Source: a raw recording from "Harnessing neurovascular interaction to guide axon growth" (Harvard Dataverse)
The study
The authors grow small vessels from human brain endothelial cells (hCMEC/D3, unlabelled) and GFP-labelled human brain pericytes in collagen/hyaluronan gels inside microfluidic devices, for use in spinal cord repair. This assay tests the vessels' barrier; no neurons or axons are described in it.

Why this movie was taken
It is one of several stage positions recorded in the barrier assay, with or without 10 U/mL thrombin; fields may overlap and need not contain a lumen. The file name indicates high-hyaluronan gel, static (read as grown without flow), and names no thrombin. Culture age is day 5 per the paper. 4-kDa FITC-dextran is perfused through the gel, outside the vessels. Grey is 488 nm fluorescence: GFP and dextran share this channel, and places with less dye look darker. Single confocal plane, 0.82 µm/pixel, 39 frames 92.6 s apart, 0 to 58.7 min. Time 0 is the first frame; perfusion onset and pump rate are unrecorded. Images are smoothed and shrunk, with one fixed contrast (gamma 0.7), and not registered: gel or focus drift can move cells or take them out of plane. Abrupt view changes and horizontal seams are artefacts. Brightness cannot be compared between movies.

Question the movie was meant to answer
How does dextran fluorescence inside any vessel lumens compare with that in the surrounding gel over time?

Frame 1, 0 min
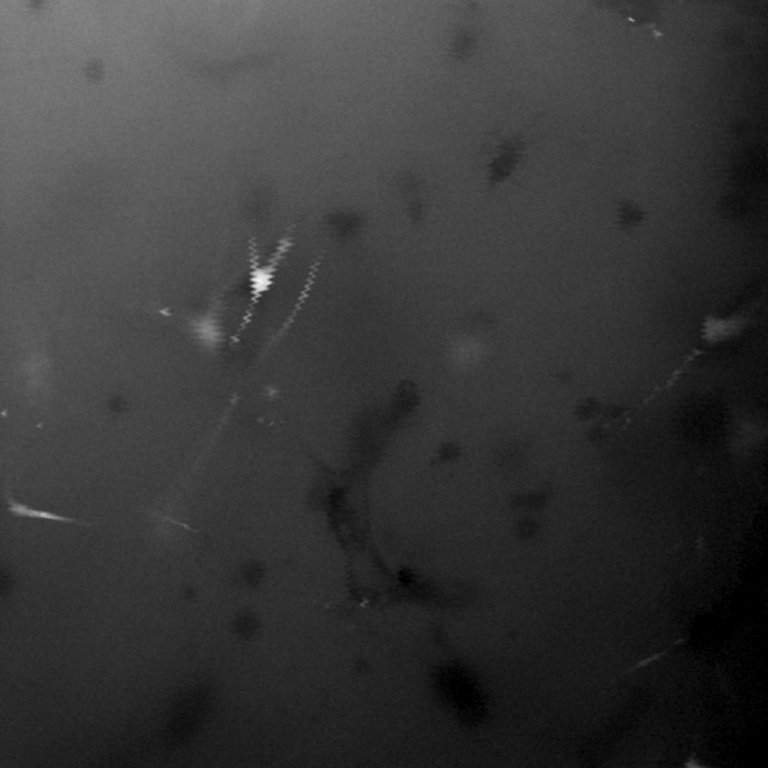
This is a small engineered piece of brain microvasculature. Unlabelled hCMEC/D3 endothelial cells and GFP-expressing pericytes share a collagen/hyaluronan gel. Endothelial cells in such gels can join into cords and open lumens. Tight junctions between brain endothelial cells normally restrict leakage between cells, and pericytes help stabilise the wall. The assay reverses the usual direction: 4-kDa dextran, small enough to move through gel pores, arrives from outside, so a tightly sealed lumen should fill later than its surroundings, while a leaky or open-ended one keeps pace. This line is only moderately tight: its monolayers pass 4-kDa dextran at about 0.0007 cm/min (PMC3623852), so by my estimate a sealed lumen 20 µm wide would fill within a minute or so unless these vessels are much tighter.

Dextran already pervades much of the gel but is unevenly distributed, falling from the upper left toward the lower right, probably because delivery is still under way, although uneven illumination could contribute. Rounded dark bodies are probably unlabelled cells excluding dye, single or in small clusters. Near the centre, a curved, branching dark structure suggests endothelial cells joined into a cord. Its broad, blurred upper arm is much darker than the gel: cells excluding dye, or a dye-poor lumen. Its lower part splits into two thin strands with nearly gel-like signal between them: either a dye-filled lumen or simply gel between two cords, which one plane cannot settle. Pericytes extend long, thin processes (their zigzag edges are a scanning artefact), but most lie apart from this structure, so pericyte coverage is not evident here. No sealed lumen can yet be identified.

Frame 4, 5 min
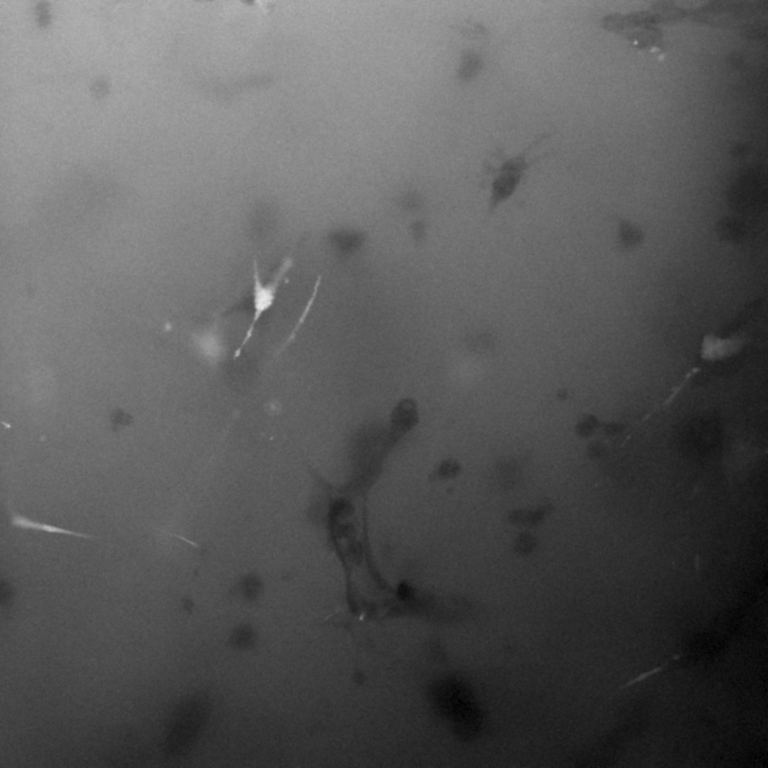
Dextran is still entering the gel: the background nearly doubles through these five minutes, with the largest gain on the already brighter side but the larger proportional gain in the dim regions, including the far corner. This catching up supports ongoing delivery as a cause of the earlier unevenness, though illumination may still contribute. By my estimate, a 4-kDa dextran could diffuse a few hundred micrometres in this time; any flow through the gel would add to that.

The unlabelled cells stay dark as dye rises around them, as expected if intact membranes exclude dextran. One now shows fine, dye-excluding protrusions, probably revealed by better contrast and less scanning jitter rather than newly grown. The central cord's two strands are clearer, and the space between them brightens with the adjacent gel, without an obvious lag. That argues against a very tight lumen there, but fits an open or leaky lumen, plain gel between cords, or even a closed lumen with only the modest tightness of hCMEC/D3 monolayers. The cells shift together, so this is drift, not migration.

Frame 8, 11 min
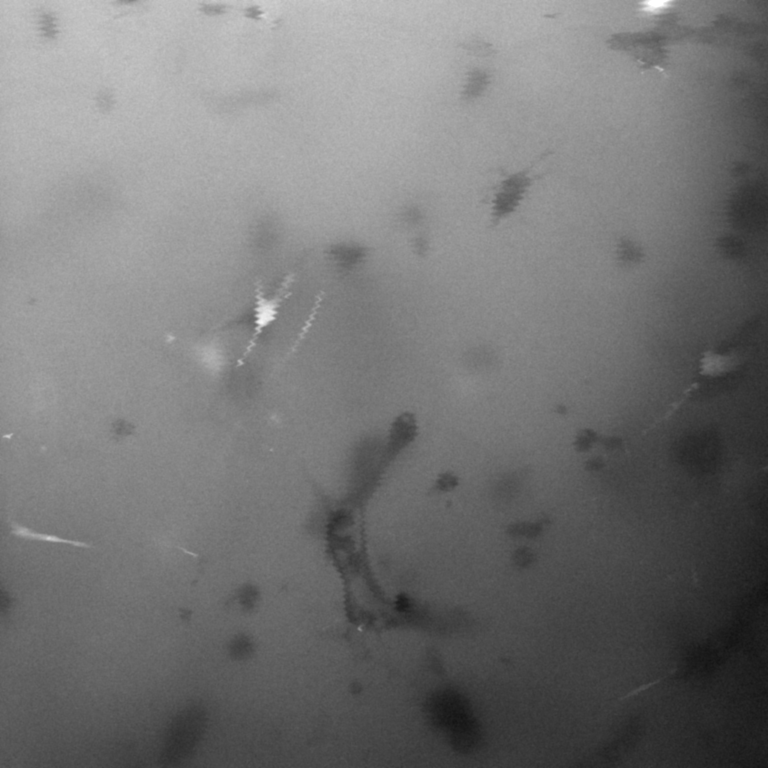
Dextran keeps accumulating in the gel, rising gradually across the upper and central field and lifting the darker regions too. A steep falloff persists along the right margin, so uneven illumination or a local barrier to dye may add to the delivery gradient.

The unlabelled cells still stand out as dye-excluding bodies, consistent with intact membranes. Between the cord's two strands the signal again rises with the adjacent gel, so nothing here suggests a barrier around that space, though it may not be a lumen at all. At the cord's upper end, a rounded cell surrounds a small paler centre, visible since 5 min and still dimmer than the gel. This could be a vacuole, a tiny lumen in cross-section, or gel in a fold, with the dark cell around it blurring into so small a space.

Thin pericyte processes look fainter mainly because dextran shares GFP's channel, so this is not evidence of retraction. All cells drift together. A bright body has entered at the upper edge of the field, beside a separate chain of unlabelled cells and far from the central cord; it is probably a GFP-positive pericyte carried into view.

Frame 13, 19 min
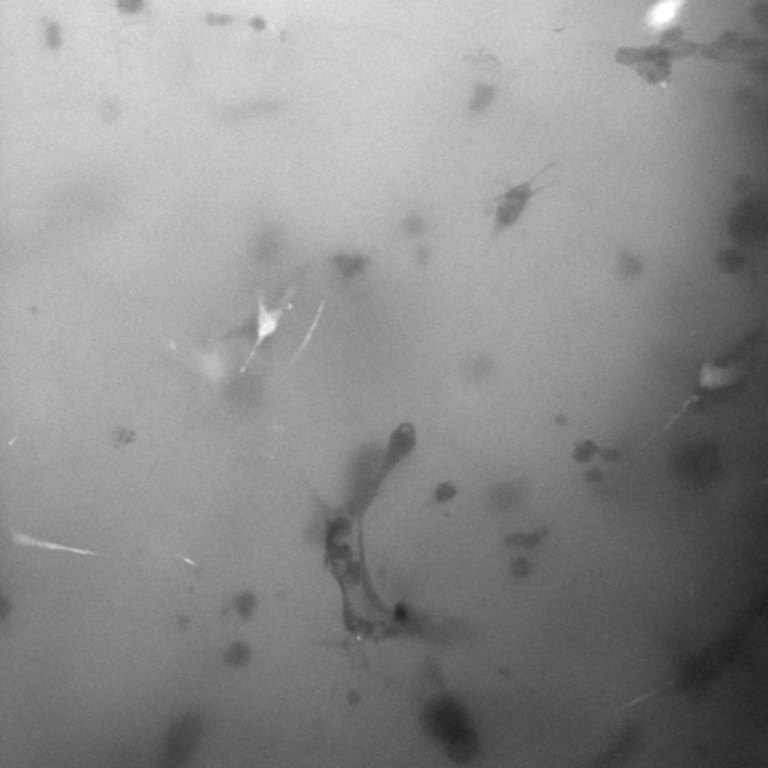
Dextran is still loading the gel. Signal climbs gradually over these eight minutes, most in the upper and central field, with no advancing front. The dim right margin brightens in about the same proportion as the gel beside it and stays in nearly the same place. That favours a fixed cause over simply late delivery; other fields of the same preparation do not share this dim margin, which makes a local obstacle likelier than uneven illumination.

The space between the central cord's strands stays slightly dimmer than the gel beside it, by about a sixth, and rises in step. Blur from the dark strands could explain so small and constant a difference, so no barrier is evident there. Sharper outlines, mostly from reduced scanning jitter, show small rounded pockets within the cord's upper split and a clear dark rim around the paler centre at its tip. These could be vacuoles or small lumens, but could also be gel between folded cells. Fine dye-excluding processes reach into the gel from the cord's lower end, probably endothelial protrusions already present.

Drift brings more of the bright, probable pericyte into view beside a chain of unlabelled cells in the upper right. That closeness is compatible with pericyte association, but contact is unproven.

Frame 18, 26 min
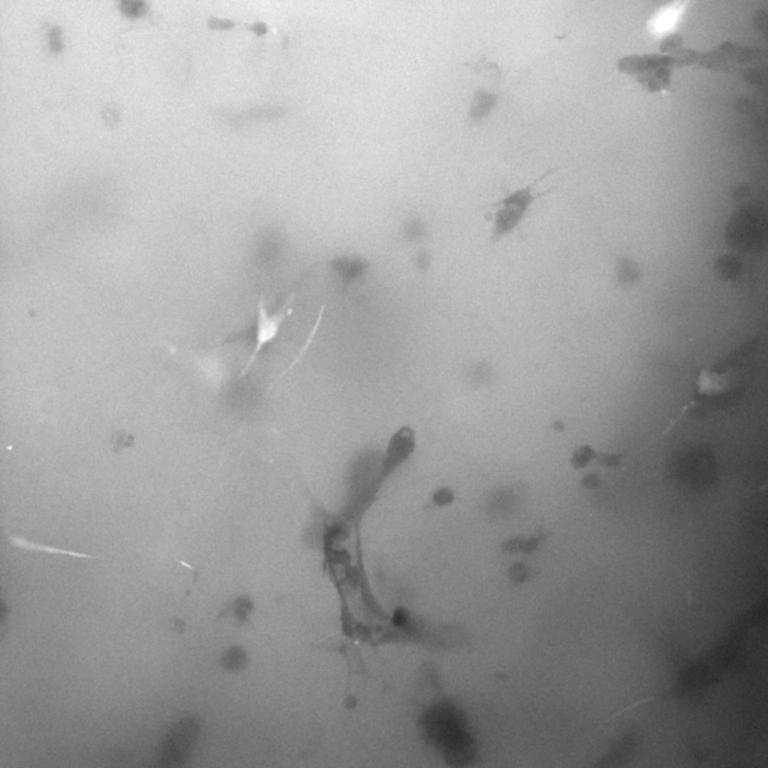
Dextran is still accumulating in the gel over these seven minutes, gradually and without a front. The rise now shows clearly in the gel right of centre, up to the dim right margin, which remains in place. Continuing delivery explains the rise, while the persistent margin still favours uneven illumination or a fixed obstacle.

The unlabelled cells remain dark, so there is no sign of widespread membrane failure. The spindle-shaped cell in the upper right now looks mottled, with a paler patch in its body. A slight focus change through a vacuole or thin region is more likely than dye entry, because its fine protrusions and outline persist.

The space between the central cord's strands again brightens with the neighbouring gel. It shows no lag, only the same slight dimness as before, so it still gives no evidence of a barrier, whether it is an open lumen or just gel. The cord's broad upper arm also brightens in proportion but stays more than a third darker than the gel, about as dark as the unlabelled cells; it is probably dye-excluding cells partly out of focus, though a dye-poor lumen is not ruled out. The right-hand pericyte stands out less mainly because dextran is rising around it; its cell body and process persist. The common shift of cells is drift, not migration.

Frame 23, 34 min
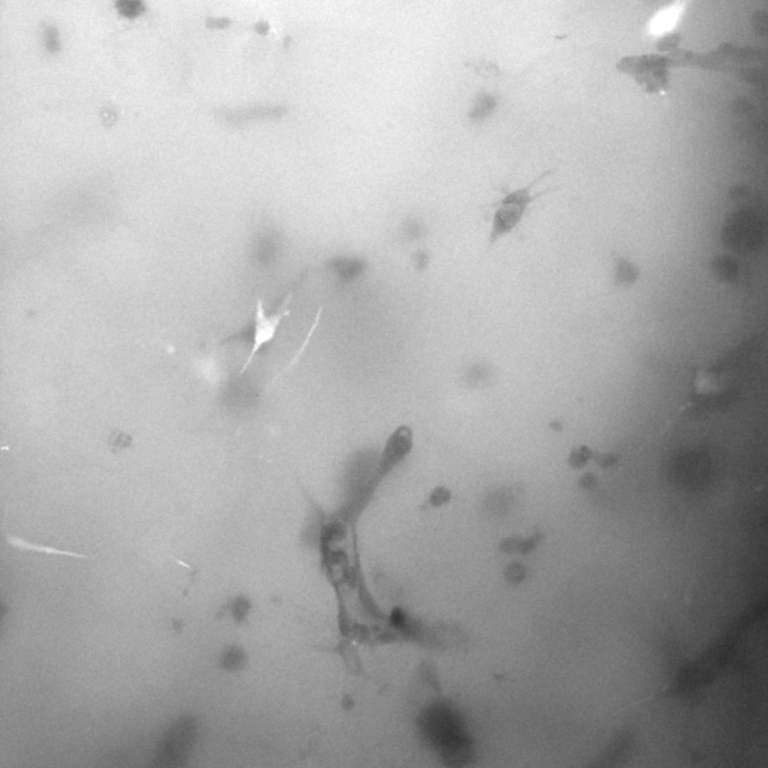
Dextran is still loading the gel, with a gradual, frontless rise that is clear across the upper and central field and no sign yet of a plateau. The right-hand margin rises in proportion to the rest and keeps nearly the same place, so a fixed obstacle or uneven illumination remains more likely than late arrival alone.

The spindle-shaped unlabelled cell now shows a paler oval with a defined rim inside its body. This favours a rounded compartment, perhaps a vacuole or the nucleus, over general dye leakage, especially as the cell's outline and protrusions remain intact. A slight focus shift probably revealed it, since detail in other cells changes too.

In the central cord, the rounded pockets between the strands look clearer, and the gap below them again brightens with the adjacent gel. The broad upper arm keeps its dye deficit, but it has no rim and no paler core, so it reads better as a mass of dye-excluding cells than as a lumen; a single plane still cannot show whether any of these spaces is enclosed. The right-hand pericyte fades further against the rising dextran, helped by defocus; its process is still traceable, so retraction need not be invoked.

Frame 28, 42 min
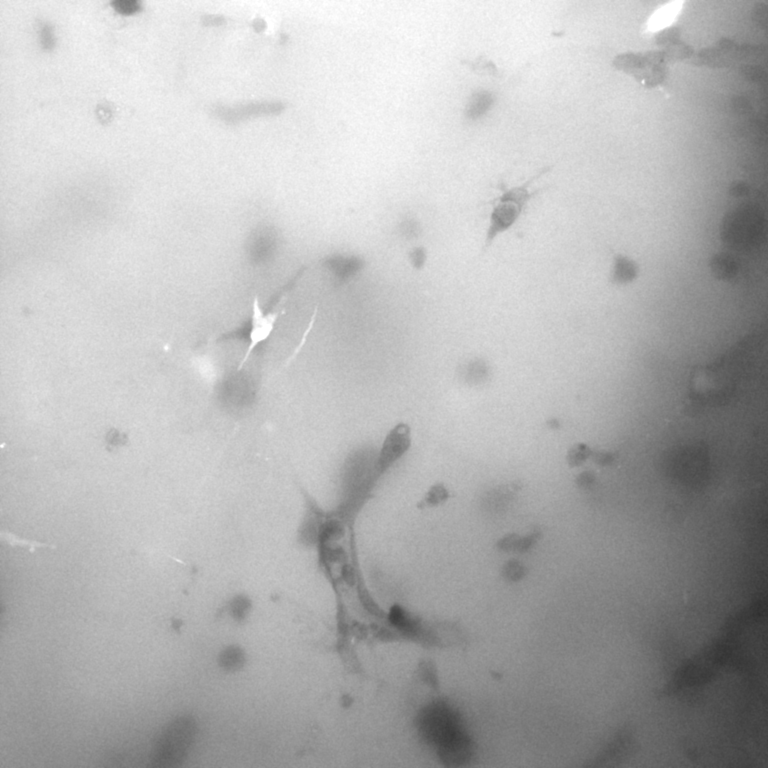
Dextran continues to load the gel, with another small, frontless rise over these eight minutes and no clear plateau. The space between the cord's strands brightens in step with the gel, so no barrier shows around it; the upper arm stays darker by the same fraction as before, as dye-excluding cells would. A row of small rounded pockets is now clearer in the cord's lower crosspiece; they could be vacuoles or gaps between cells.

The spindle-shaped cell's inner compartment now has a crisp, complete rim, but its interior stays darker than the gel. That fits a nucleus or a dye-poor vacuole and argues against free dextran entry.

The pericyte process near the left edge fades and looks about 25 µm shorter, while an unlabelled elongated cell beside the central pericyte sharpens and the clump in the upper-right chain pales. Such mixed changes across separate cells point to a slow focal shift through the gel, so the process has probably left the plane, though some retraction cannot be excluded. The gel's common drift, which had slowed to a halt, now runs slowly back the other way. The right-hand pericyte is now barely distinguishable, through defocus and rising dye.

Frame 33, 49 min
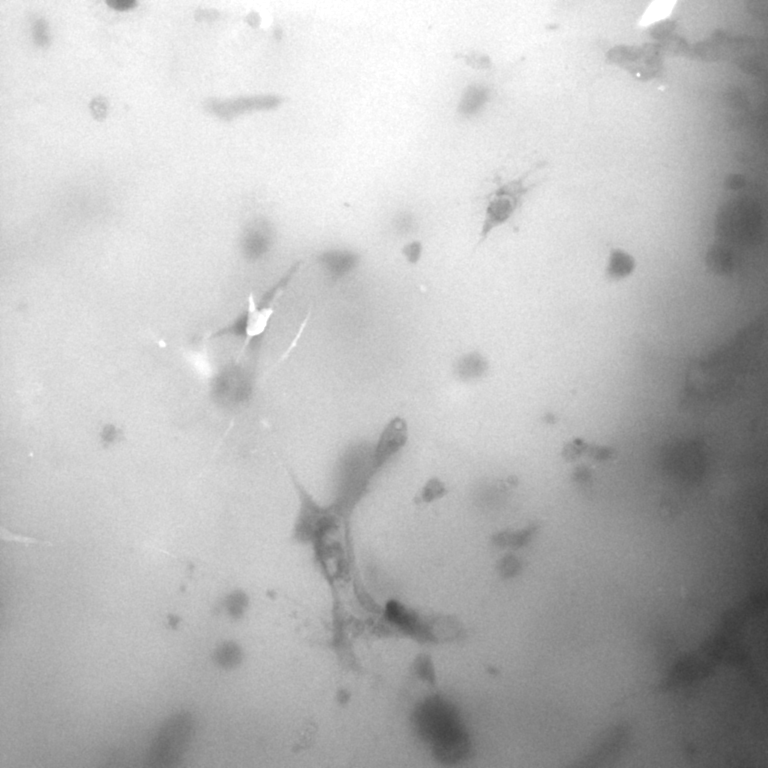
Dextran loading has nearly levelled off to the eye: the gel brightens only slightly over these seven minutes, mostly in the upper and central field. Delivery may be nearing balance there, although the persistent dim right margin shows that signal is still uneven.

Most other changes fit the slow focal shift. A rounded unlabelled cell right of the spindle-shaped cell sharpens and darkens, so it still excludes dye, while the spindle cell's inner rim blurs. The left pericyte process is fainter but barely shorter, which weakens the case for retraction.

The new plane shows more of the cord. Its lower right arm now holds a pale, rimmed oval about 15% dimmer than the adjacent gel: perhaps a vacuole, a lumen or enclosed gel. Its dye deficit is small, far less than that of the unlabelled cells, and blur from its dark rim and neighbouring cell could account for it; its earlier filling was not seen. The slender protrusion at the cord's upper split looks longer, and a faint probable pericyte process lies beyond it. Neither growth nor contact can be inferred.

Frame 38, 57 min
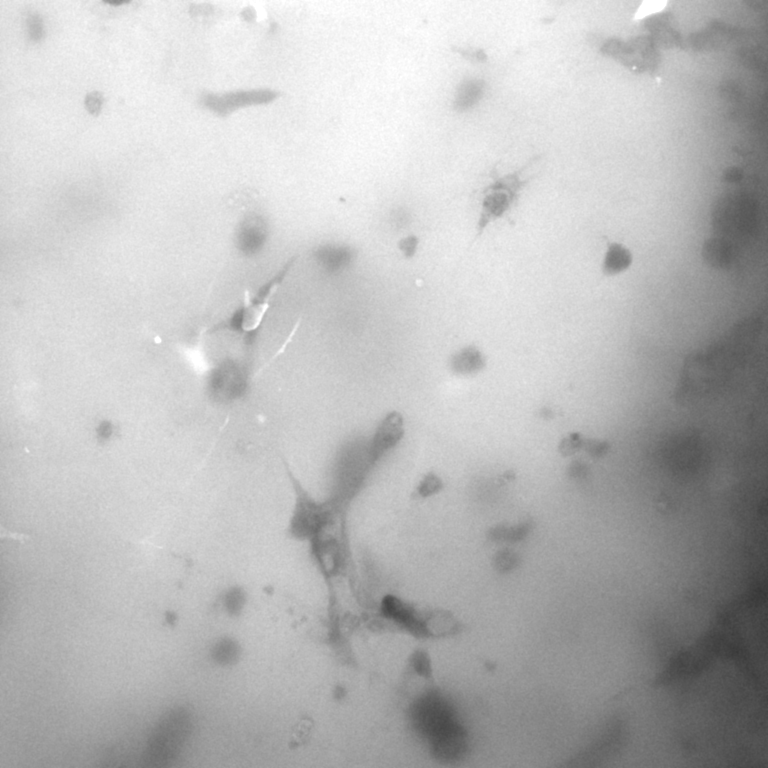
Dextran in the gel is now close to a plateau: over these eight minutes the background rises barely, if at all, while the dim right margin persists. Supply and spread are probably near balance across most of the field, though this is not a uniform dye concentration.

The pericyte beside the upper unlabelled cell gradually changes from a solid bright body to a bright rim around a greyer centre. GFP loss or injury is possible, but its neighbouring pericyte sharpens and several unlabelled cells become crisper, so the continuing focal shift is likelier.

The cord's strands blur, while the rimmed oval in its lower right arm stays distinct and still about 15% dimmer than the nearby gel, with no catching up at the plateau. That steadiness fits blur from its rim, or a compartment that dye reaches only partly. The cord's broad upper arm remains the darkest candidate space, nearly 40% below the gel since the dye was still arriving. A lumen walled by hCMEC/D3 cells of ordinary tightness should have filled by now, so dye-excluding cell bodies are the likelier reading. The movie therefore gives no clear evidence of a working barrier here, but it does not demonstrate leakage either, because no enclosed lumen was established. Unlabelled cells still exclude dye, arguing against widespread membrane failure.

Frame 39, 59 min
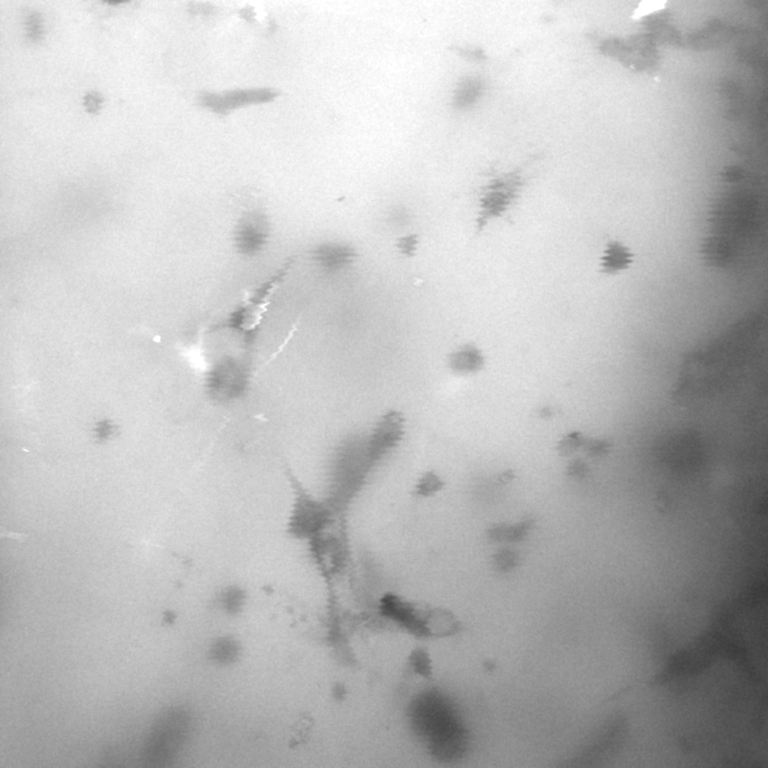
The system did not visibly change over this last minute and a half. Dextran signal in the gel holds near its plateau with the right margin still dim, and the unlabelled cells still exclude dye. The ragged cell edges are scanning jitter, not blebbing or new protrusions. The pericyte beside the upper unlabelled cell keeps its bright rim and greyer centre, so it shows no clear further loss of GFP, although so short an interval cannot separate a focal shift from injury.

The rimmed oval in the cord's lower right arm and the space between the strands remain some 10–15% dimmer than the adjacent gel, little enough for blur from the dark cells around them. The broad upper arm remains nearly 40% dimmer. For the question asked, the first two spaces loaded almost as fully as the gel, and could be open or leaky lumens, vacuoles or plain gel between cells; the arm stayed dark, but as cells do. A single plane without an established lumen cannot decide, so this field gives no measure of barrier function.

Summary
Unlabelled cells, presumably hCMEC/D3 endothelium, and GFP-pericytes share a collagen/hyaluronan gel into which 4-kDa FITC-dextran spreads from outside. Intact membranes exclude dye, so cells appear as dark shapes. A lumen behind tight junctions should fill later than the gel, whereas an open or leaky one should keep pace.

At 0 min dextran was already present but uneven. It rose without a visible front, fastest at first: about half of the total gain came within 14 min. It then slowed and levelled off by 49–59 min. Dim regions partly caught up, as continuing delivery predicts. The dim right margin persisted, suggesting a local obstacle or uneven illumination; three other fields of this preparation lack it, which favours the obstacle.

The unlabelled cells stayed largely dark, arguing against widespread membrane failure. The central branched cord, probably endothelial, kept its overall arrangement. The gel carried its cells along together, about 35 µm in the first half hour and then slowly partway back, perhaps as it deformed under perfusion. The focal plane also slowly shifted, probably explaining the pockets, processes and pericytes that appeared or faded. Neither directed migration nor vessel growth was established.

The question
This movie does not answer the question clearly; at most it gives a partial, local comparison. The space between the cord's strands held a nearly constant 83–89% of the adjacent gel's signal from start to plateau, without a lag. The rimmed oval in the lower right arm held about 85% at 49–59 min, but its filling was not seen in focus. Blur from neighbouring dark cells could explain both small deficits. The cord's broad upper arm, about 30 µm wide, stayed nearly 40% darker than the gel from 5 to 59 min. It is the only large candidate to keep a clear deficit, but it is out of focus, lacks a visible wall and is about as dark as single cells, so it is more likely a mass of cells than a sealed lumen.

No enclosed lumen was established: these spaces could be lumens, vacuoles, gel or cells. Even a closed lumen might show no deficit, because hCMEC/D3 monolayers pass 4-kDa dextran fast enough (PMC3623852) to fill a 20 µm tube in about a minute by my estimate, far quicker than this gel loaded. Focal drift and pre-existing dye also prevent a permeability estimate, and this field alone cannot test thrombin.

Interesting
First, unlabelled cells contain or enclose rimmed spaces: the cord's tip and the spindle-shaped cell at 34 min, and the cord's lower right arm at 49 min. In other endothelial cultures, intracellular vacuoles fuse to build the lumen (PMC5598984). The spindle cell's compartment, about 40% darker than the gel, could instead be its nucleus. The rims are clear, but their identity is uncertain. Z-stacks with membrane, nuclear and podocalyxin labels would distinguish these.

Second, a GFP-positive pericyte lies beside an elongated unlabelled cell above the cord, clearest at 49 min. This could be early pericyte recruitment or chance overlap; proximity is fairly certain, contact is not. An endothelial label, laminin staining and three-dimensional imaging would test it.

Third, many unlabelled cells remain single or in small rounded clusters throughout. Poor assembly, cell stress or cross-sections of longer cells could explain this; I am moderately confident that at least some are isolated. CD31 and viability staining in z-stacks, compared across hyaluronan and flow conditions, would separate these.

